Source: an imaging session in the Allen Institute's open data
# A motor cortex neuron earns water for nine minutes, then its circuit returns towards rest

For twelve minutes, one neuron in a mouse's motor cortex controlled the animal's water supply. The expected story is that the neuron gradually learns to fire harder. This one did something else. It won the first 18 trials in a row, more than doubled the size of its bursts for about 40 seconds, and then went back to its original size. After nine and a half minutes it began to miss most trials, and a minute later it had nearly stopped bursting.

The cells around it help to explain this. The neuron was the last to join a wave of activity that followed the start of a trial. When it failed at the end, the wave had largely faded too, and the local population partly resembled its state before the task began. Three cells that prefer rest had grown more active, and one of them had been gaining ground for minutes while the mouse was still succeeding. In this session, the lasting change in performance came with a change of circuit state, not with any visible learning.

## The circuit and the task

Layer 2/3 of the primary motor cortex combines input from sensory cortex, frontal cortex and thalamus. Its excitatory cells connect to one another and to the deeper neurons that send commands out of the cortex. A brain-computer interface gives one of these cells a known job: the experimenter decides that this "conditioned neuron" moves a device, and the brain must find a way to activate it.

The mouse was an eight-month-old, head-fixed female whose excitatory neurons made the calcium indicator GCaMP6s. Twenty-six hand-picked cells, 125 micrometres deep, were imaged about 19 times a second, first during roughly four minutes of rest and then over 65 complete trials. Her earlier training is not documented in this recording.

Each trial began with the water spout withdrawing and a tone sounding. Whenever the conditioned neuron's fluorescence exceeded a fixed threshold, the spout stepped closer, faster for a brighter signal. Eleven steps, about 6 mm, within ten seconds made water available at the next lick. The next trial began about six seconds after reward, and only once the neuron had been quiet for half a second. The mouse earned 53 rewards.

Activity is given as a percentage rise above each cell's baseline fluorescence, and changes in it as percentage points. A "burst" is a large calcium transient, which probably reflects several spikes.

In the published study of this task, conditioned neurons were chosen for responding weakly to trial start. Mice typically improved over tens of trials, and the conditioned neuron's response grew about 2.2-fold by trial 40 while most other cells changed little (Daie and colleagues, 2026, bioRxiv preprint). All the measurements below come from this one session.

## The neuron was useful from the first trial

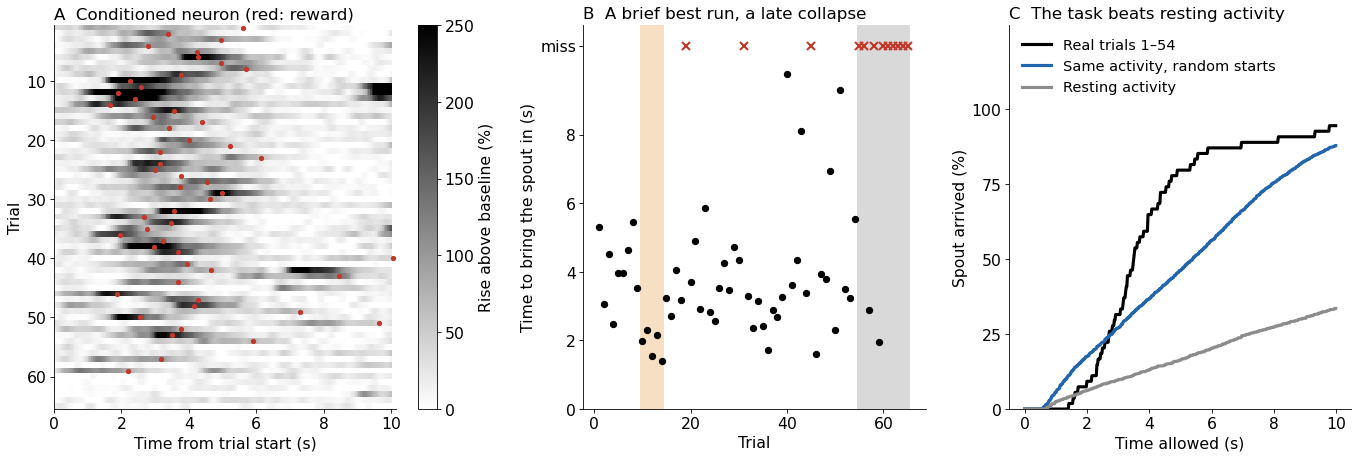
The conditioned neuron brought the spout in on 51 of the first 54 trials. It usually did so with a single burst, and 78% of the steps came in the last 1.5 seconds of the approach.

Its resting activity would not have been enough. Replayed through an approximation of the spout's rule, which reproduced 63 of the 65 real outcomes, that activity succeeded in only about a third of ten-second windows. The threshold was nevertheless generous: on late trials with no burst at all, small fluctuations still moved the spout by one to six steps.

The neuron was only moderately more active in the task. It produced 5.7 bursts a minute against 4.0 at rest, with a typical peak of 147% against 107%. Its bursts also came at the right time. The spout arrived within five seconds on 80% of the first 54 trials. The same activity with random starting times would have managed 46%, and resting activity 16%. Timing mainly bought speed, since with the full ten seconds even random starts succeeded 88% of the time.

Success came too early to have been built by that day's rewards. The likely explanation is that the neuron already received input linked to the trial, whether from earlier training or from something the mouse habitually did when the spout withdrew.

## It found a better solution and did not keep it

On trials 1 to 9, the neuron's median peak was 151% and the spout took 4.0 seconds to arrive. On trials 10 to 14, the peak was 359% and the spout took 2.0 seconds. Five consecutive trials that fast appeared in only one in a thousand random orderings of the first 54 trials.

The surge was shared by a few cells. Around the spout's arrival, the conditioned neuron was about 120 points more active than on the first nine trials, and two other cells gained about as much. None of the other 23 gained more than 35 points, and 15 declined. A general brightening of the tissue cannot explain that pattern.

Then the gain disappeared. Over trials 15 to 54, the median peak was 150% and successful approaches took 3.5 seconds. Across the first 40 trials, speed showed no trend (rank correlation −0.04). Large bursts still occurred, but singly.

Had the recording ended at trial 14, it would have looked like rapid learning. A change that reverses within a minute is more easily explained by a passing change in input than by lasting synaptic strengthening. One guess is that there was little pressure to keep it, because an ordinary burst earned the same water only a second or two later.

## The neuron fires at the end of a wave

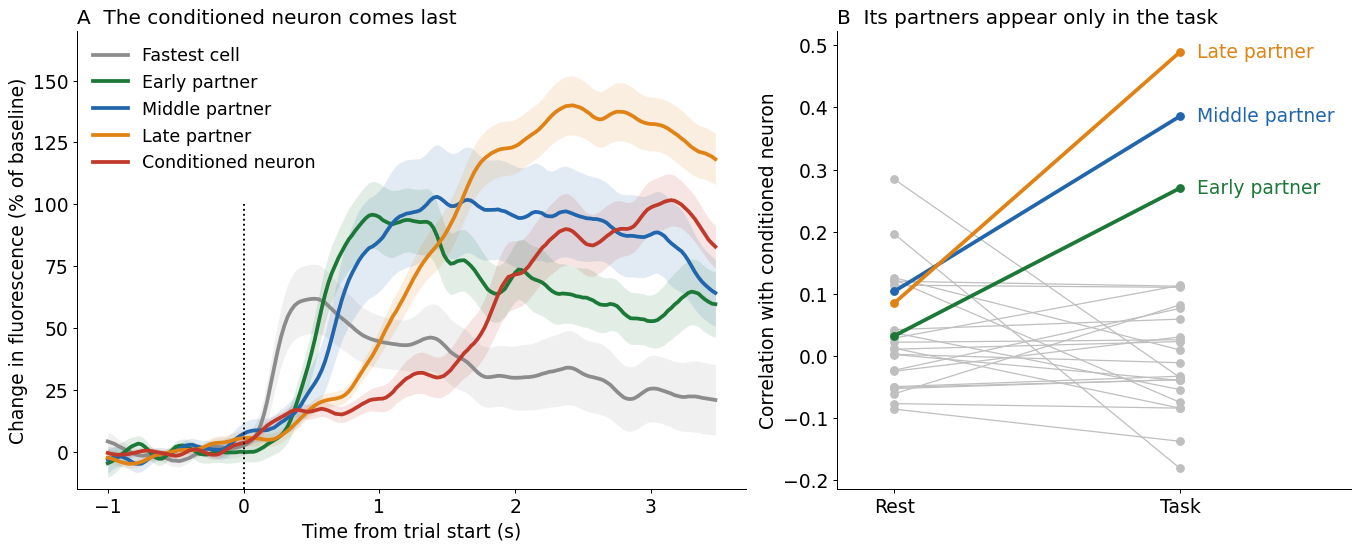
Sixteen of the 26 cells became more active in about the first second of a trial, and one became less active. Six rose clearly beyond the signal that all cells shared, so the weaker responses may partly be light from surrounding tissue. The fastest cell reached half of its average peak about 0.2 seconds after the spout began to withdraw. Most followed between 0.3 and 0.9 seconds. The conditioned neuron came last, at 1.8 seconds, far too late for a simple sensory response to the tone.

Three cells tracked it most closely. These early, middle and late partners reached half of their peaks at 0.55, 0.7 and 1.3 seconds. On 36 of the 45 trials in which both responded clearly, the late partner rose before the conditioned neuron, with a median lead of about half a second.

The partnership belonged to the task. The three cells correlated with the conditioned neuron at 0.27, 0.39 and 0.49 during the first 54 trials, but at only 0.03, 0.10 and 0.09 during rest. Together, the other 25 cells predicted 22% of the conditioned neuron's variance in held-out stretches of the task, and none at rest.

The order suggests a chain in which each cell excites the next, but the evidence for a chain is weak. Beyond their shared average timing around trial start and reward, the correlations shrank to 0.09, 0.20 and 0.08. A delayed rise in a partner did not reliably mean a delayed rise in the conditioned neuron. On two of the three mid-session misses, the late partner responded normally and the conditioned neuron did not follow in time. These cells more probably draw on a common, slowly developing drive.

That drive probably accompanies a movement. The body was not tracked here, but the brain shifted in the same direction at the start of every trial from 2 to 54, by about 0.8 micrometres on average. During rest, seven episodes of brain motion, presumably fidgets, recruited 12 cells, including the early and late partners. They did not significantly recruit the conditioned neuron, and brain position predicted only 7% of its variance in the task. It therefore did not simply report moving, though it may follow a specific posture or gesture.

## Drinking quiets most of the circuit

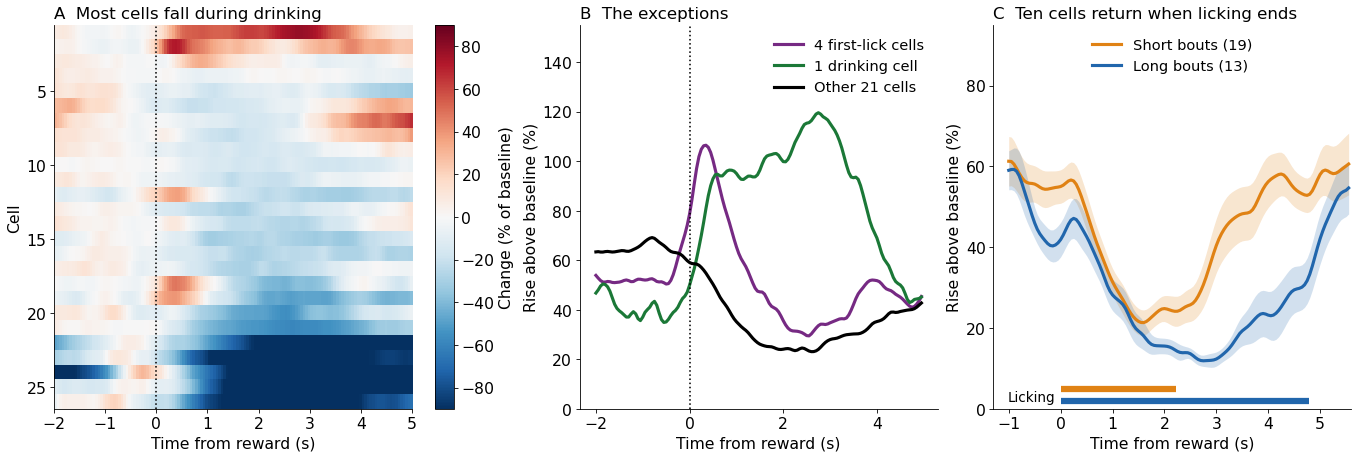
The mouse anticipated the spout. Her rewarded lick came a median of 0.06 seconds after it arrived, and on 21 of 53 rewarded trials her tongue touched it slightly before it had finished the approach.

Four cells marked this moment. They reached half of their peak between 0.2 seconds before and 0.1 seconds after the rewarded lick, and peaked about a third of a second after it. They then faded although licking continued at nearly eight licks a second. All four also fired during fidgets at rest, so they more probably signal the movement that launches a licking bout than the water itself.

Most of the circuit then went quiet. Two seconds into drinking, 18 of the 26 cells were less active than in the second before reward. The population average fell from 63% to 30%, close to its resting value of 36%. Only one cell was significantly more active, by 65 points, and it stayed high through the bout. Seventeen cells still fell after allowing for brain motion.

Some of the fall is simply calcium clearing after the trial's bursts. But ten cells dropped below their level in the wait before a trial, by as much as 90 points, so drinking interrupted activity that they otherwise maintained.

These cells therefore seem more concerned with obtaining water than with consuming it. Local inhibition could silence them during drinking, or their excitatory input could lapse while other regions run the tongue. Calcium signals from excitatory cells cannot distinguish the two.

## Ten cells return when the tongue stops

Ten cells, largely the same ones, came back after the last lick, typically about 0.9 seconds later and before the next trial began. Licking bouts lasted from 1.7 to 5.8 seconds, which makes it possible to ask whether these cells follow a clock started by the reward or the end of drinking itself.

They followed the drinking. About three and a half seconds after reward, the returning cells had recovered by 24 points if the bout had been short, and by only 4 points if it was long and still under way (p = 0.001, in trials not used to choose the cells). Bouts shortened as the session went on, but the relation held after allowing for that. It was not significant in the average of all 26 cells, so it belongs to a subgroup.

The interval between trials thus contains two circuit states, drinking and waiting, and the mouse's own behaviour sets the boundary. Daie and colleagues also describe activity tied to the end of consumption. Here it could reflect release from inhibition, a change of posture, or preparation for the next attempt.

## One trial leaves little trace on the next

In the published study, stronger activity before a trial predicted a faster trial. These cells showed no such effect. Their activity in the preceding 1.5 seconds did not predict speed in held-out trials, and no single cell was a reliable predictor. With only 25 neighbours and about 50 trials, a modest effect could have been missed.

The conditioned neuron's peak on one trial was also unrelated to its peak on the next (rank correlation −0.05). The only hint of carry-over was that trials were slower when the mouse had stopped licking longer before they began (0.33). This was one of several relations examined and is tentative.

The wave at trial start was much weaker on average after a miss, as though failure discouraged the circuit. Yet the three isolated mid-session misses were followed by population responses of 22 to 27 points, no smaller than the 19 points that followed rewards. The weak responses after misses all belonged to the end of the session. They probably reflect a change of state, although the cue was also weaker then, because a spout that has barely advanced barely withdraws.

## At the end, the circuit returns towards rest

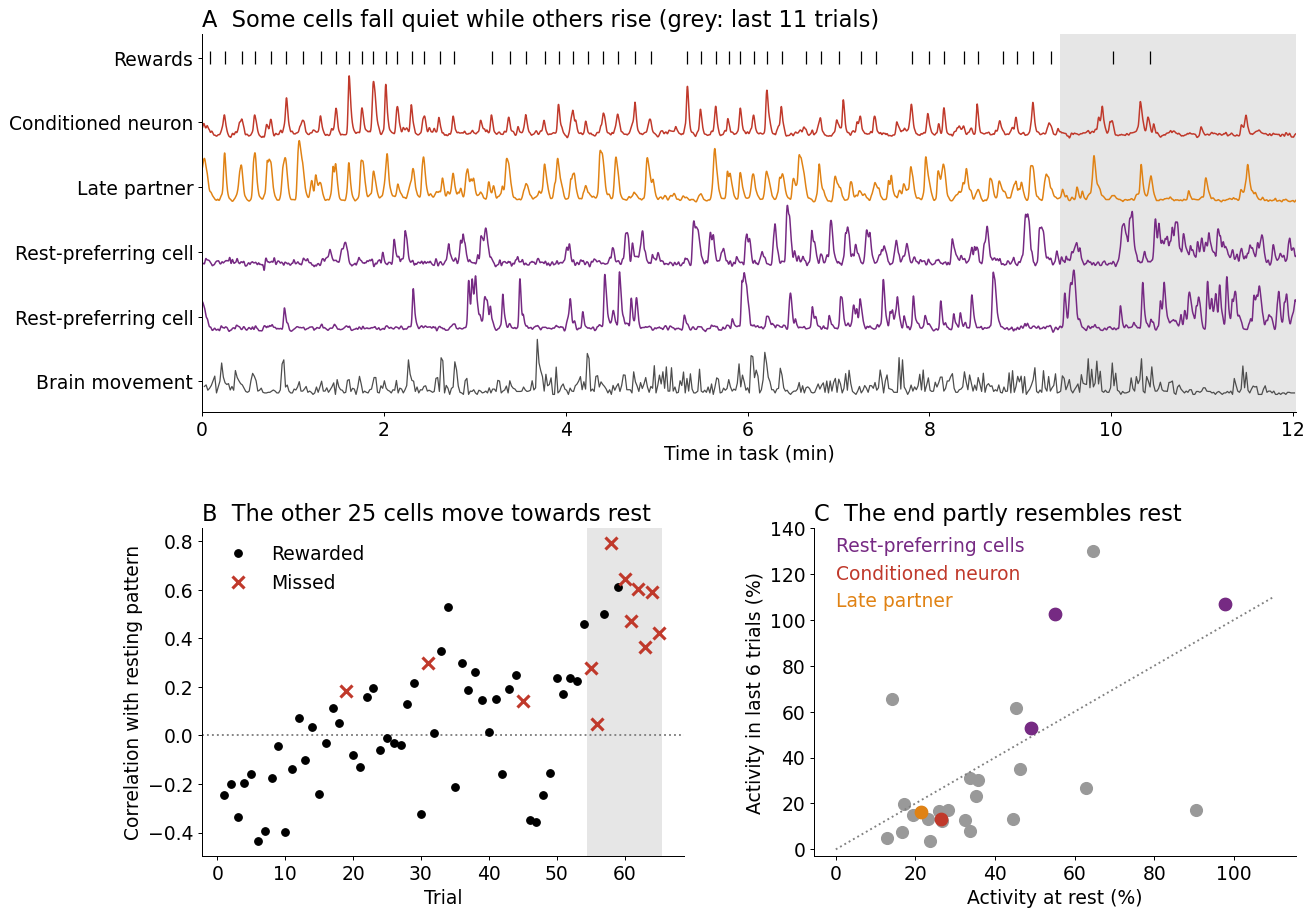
The mouse missed nine of the last eleven trials, although the threshold had not changed. In those trials the population's response to trial start averaged 2 points, about a tenth of its earlier size, though three of the misses opened with a normal wave. The late partner, which had responded on 46 of 53 earlier trials, responded on three of eleven.

The conditioned neuron lost its timing first. Over trials 55 to 59 it still burst about five times a minute, but its two largest bursts, both above 220%, came within three seconds after the deadline, when they were useless. In the last six trials, about 90 seconds, it burst only twice.

The circuit did not dim uniformly. During those six trials, 16 cells were less active than in any equally long stretch of the first 54 trials. Three cells were more active than in any such stretch. All three had also been more active during the opening rest than during the task.

The pattern of activity across the other 25 cells now correlated with their resting pattern at 0.57, against 0.05 over the first 54 trials. The three rest-preferring cells carried much of this resemblance, which fell to 0.36 without them. The three isolated misses earlier on reached only 0.14 to 0.30, so ten seconds without reward was not enough to produce this state.

Part of the shift came while performance was still good. The correlation with rest rose from −0.31 in the first 18 trials to about 0.2 in the next 36. One rest-preferring cell averaged 27%, 45% and 67% in successive thirds of the first 54 trials, then 103% in the last six. At rest it had averaged 93%. A second rose early and then levelled off. Meanwhile the mouse's drinking bouts shrank from a median of 35 licks in the first nine trials to 22 after trial 18. The first cell was not just filling the extra waiting time, because it also grew more active at a fixed delay after the last lick.

The main rival explanation is optical. The brain settled about 1.6 micrometres sideways from its earlier average position, and allowing for position statistically removes the resemblance to rest (correlation about 0.1). Position and circuit state therefore cannot be cleanly separated, which is also what would happen if the mouse relaxed her posture.

Other observations argue that the cells remained in view. The conditioned neuron's baseline fell by only about 7%, and one of its last two bursts was of normal size. Twelve of the 16 quietened cells gave at least one burst of their usual size after the final reward, many during brief bouts of brain motion. Overall, the brain's second-to-second movement halved in the last six trials, reaching its resting level, as expected if the animal had become still.

The best reading is that the mouse disengaged. Fading thirst is a plausible cause, though she still licked promptly for her two late rewards, so she had not stopped accepting water. Related effects are known elsewhere. Hippocampal place codes degrade when mice disengage from a task (Pettit, Yuan and Harvey, 2022, Nature Neuroscience). In deeper motor cortex, the change from quiet wakefulness to movement suppresses some neurons and excites others, the latter partly through noradrenaline (Schiemann and colleagues, 2015, Cell Reports). That a decline in such arousal signals drove the changeover here is a guess.

## What this session suggests

This small population passed through a repeating cycle: a wave at trial start, a late burst in the conditioned neuron, quiet during drinking, and the return of waiting cells. The conditioned neuron earned water while that cycle ran. At the end it could still burst, but trial start no longer reliably recruited it or its partners.

These are 26 selected cells in one mouse, and their signals include some light from surrounding tissue, so the fractions are not a census of layer 2/3. No connections were measured. Within those limits, the session shows that a neuron can control a device well without any lasting growth in its response, and that a few of its neighbours can begin drifting towards rest minutes before that control fails.

